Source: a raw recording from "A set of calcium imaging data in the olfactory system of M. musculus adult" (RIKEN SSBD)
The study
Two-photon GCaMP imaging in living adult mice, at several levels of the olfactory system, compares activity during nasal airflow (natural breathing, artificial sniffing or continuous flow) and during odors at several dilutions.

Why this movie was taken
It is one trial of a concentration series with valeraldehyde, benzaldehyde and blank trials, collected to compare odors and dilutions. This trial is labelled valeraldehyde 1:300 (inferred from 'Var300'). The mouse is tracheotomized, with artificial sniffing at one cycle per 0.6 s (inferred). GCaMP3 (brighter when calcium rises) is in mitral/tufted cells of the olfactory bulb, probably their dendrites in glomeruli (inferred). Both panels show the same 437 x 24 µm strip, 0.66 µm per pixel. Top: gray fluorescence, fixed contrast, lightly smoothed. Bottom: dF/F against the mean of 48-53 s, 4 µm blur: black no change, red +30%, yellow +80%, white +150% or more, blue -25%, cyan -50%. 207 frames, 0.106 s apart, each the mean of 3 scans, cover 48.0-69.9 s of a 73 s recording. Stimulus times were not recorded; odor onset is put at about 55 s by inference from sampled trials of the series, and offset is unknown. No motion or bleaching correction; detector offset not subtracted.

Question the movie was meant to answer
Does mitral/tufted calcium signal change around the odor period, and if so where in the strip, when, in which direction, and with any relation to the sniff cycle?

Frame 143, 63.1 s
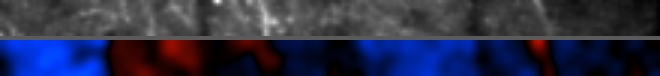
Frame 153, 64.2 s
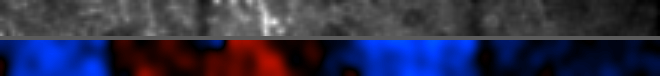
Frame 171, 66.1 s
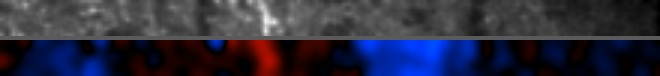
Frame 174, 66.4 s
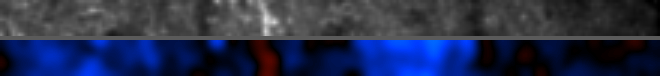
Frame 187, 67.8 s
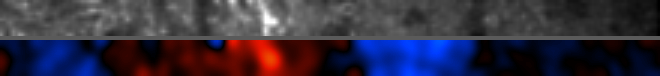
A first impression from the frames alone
The strongest responder falls into a flat, pulse-free depression that outlasts the odor by more than six seconds. In the frames, dendrites that reached about 60-95% above baseline fall below it after 62 s. They settle about 20% low by 64 s and stay there to 69.9 s with sharp borders, while the adjacent middle dendrites pulse at every sniff. Their own pre-odor swing of roughly 13% shrinks to about 2%. Bleaching fits poorly because neighbours recover, and movement fits poorly because it should still modulate this tissue. The flatness suggests that these cells' ongoing, airflow-driven input is removed, not merely offset. Presynaptic GABA-B or D2 depression of sensory terminals, receptor-neuron adaptation, lasting inhibition or an afterhyperpolarization could each do this (inference). The odor may therefore erase the airflow signal in the very glomerulus it activated, which bears on the study's airflow-versus-odor comparison.

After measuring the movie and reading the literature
Odor-excited bulb zones dim and go quiet
In one mouse, 7 of 10 odor-excited recordings of patches in the olfactory bulb later dropped below their resting brightness and nearly stopped following the sniff rhythm for at least two seconds, against 1 of 14 unexcited recordings and 0 of 6 without odor; the clearest case stayed flat for six seconds.

What cannot be tested comes first. No movie here shows sensory axons, a drug, a second animal or focus in depth, and odor times are inferred. The cause is therefore open, and every count comes from one field in one mouse.

In this mouse, artificial sniffing makes mitral/tufted dendrites brighten and dim each cycle without odor. In the zone responding best to valeraldehyde 1:300 the swing is about 21%. Odor raises the zone by 105% on average; it crosses baseline at 62.1 s and sits at -30% from 64 to 69.9 s, swinging only 0.8-2.3%. The first reader saw a real event and understated it. Adding back a tenth of the old swing would have been detected, and small blocks are flat too, so this is not cancellation. The mid zone keeps swinging by 19-25%.

Over four odor trials, 7 of 10 excited zone-trials became both dim and flat for at least two seconds, against 1 of 14 unexcited ones and 0 of 6 in the blank. Only 3 of 10 held it for three two-second windows. When benzaldehyde 1:8100 drives the far-left zone instead, that zone goes flat and the other recovers quickly.

Several measurements go against a tidy story. The largest response (benzaldehyde 1:900, far-left) was followed by six seconds of pulsing above baseline. At valeraldehyde 1:100 the strong zone kept pulsing to about 66 s. Four of 14 unexcited zone-trials, all dim right-hand zones, also lost their swing, already during the odor. So the depression is neither graded simply with response nor, for the swing alone, confined to activated tissue. Fine contrast in the depressed zone fell 26%, as dimmed dendrites would cause, though a local focus change is not fully excluded.

Processing is unlikely to have made it. Averaging three scans gives about 5.7 frames per sniff and attenuates the rhythm equally before and after. The measurement uses the gray panel, not the blurred color one. It is a single-plane strip, with no depth projection. The excerpt stops at 69.9 of 73 s, so the end of the depression is cut off, and the fixed baseline cannot create the fivefold fall in SD/mean. Bleaching fails because brightness and swing are back in the next numbered trial.

The simplest inference is near-silence of these cells: the depressed level resembles neighbours suppressed during odor. Receptor adaptation, terminal or postsynaptic inhibition, or intrinsic adaptation could each cause it.

The nearest opened paper, PMC13066794, already reports seconds-long inverted OFF responses, including post-odor suppression, in mitral/tufted glomeruli. Left as possibly new is the near-loss of the airflow rhythm. The likely source paper (Iwata and colleagues 2017) could not be read and may plot these traces. I rate it a clean extra case of a known aftereffect.

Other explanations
(1) Bleaching or photodamage: under 5%. Borders follow the odor zone, and the strong zone's F0 (0.250 to 0.285) and swing return next trial. (2) Motion or focus: about 5%. Lateral x shift is small and the mid zone keeps contrast and swing; z is not measured and local contrast did fall 26%. (3) Display, baseline or detector offset: excluded; SD/mean itself falls fivefold and a positive offset only deepens the drop. (4) Altered nasal airflow: under 5%, mid keeps its swing. (5) Sniff-frequency drift: excluded for Val300 strong, broadband SD falls from 7.7% to about 1%. (6) Lateral or field-wide inhibition: open. In 4 of 14 unexcited zone-trials (right and farR, both valeraldehyde trials) swing also fell below 35% of its pre-odor value, already during the odor (7-10% to 1-2%), at only -3 to -9% level. Loss of swing alone is thus not specific to activated tissue (8 of 10 excited, 4 of 14 unexcited).

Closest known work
Nearest, opened: PMC13066794, mouse and locust, iScience 2026. Same: two-photon mitral/tufted glomerular imaging, about 5 s odors, OFF patterns anticorrelated with ON, suppression of glomeruli after odor offset and rebound of suppressed ones, for seconds. Differs: awake GCaMP6f; the passages read do not treat airflow-locked swing; its limitations call concentration scaling untested. What is left as new: near-complete loss of the airflow-locked swing during that suppression, in one animal. Others opened: PMC8474650 most output glomeruli return to baseline, 2/500 show an off increase then suppression; PMC5719977 mitral adaptation to continuous odor, cites Patterson and colleagues 2013 on odor afterimage (PMC3761593, not available); PMC13116878 basal glomerular activity partly airflow-driven; PMC7378796 sniff-locking in OSNs and mitral/tufted cells; PMC4585128 habituation after 30 s odor, attributed to reduced peripheral input. PMC3610170, PMC4672005, PMC6397952, PMC3578271 and PMC8127944 opened, no match in passages read; PMC10957668 opened only to look for Iwata, no match.

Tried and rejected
Tested and rejected for the main event: bleaching, x motion, duplicate frames, saturation, detector offset, frequency drift, simple dimming, and phase cancellation between sub-areas. Rejected as claims: 'bigger response, deeper or longer depression', and 'only activated tissue loses its swing'. Could not be run: z-registration, sensory-axon imaging, drug block, a second animal, the last 3 s of each recording, and another trial (27 not available).

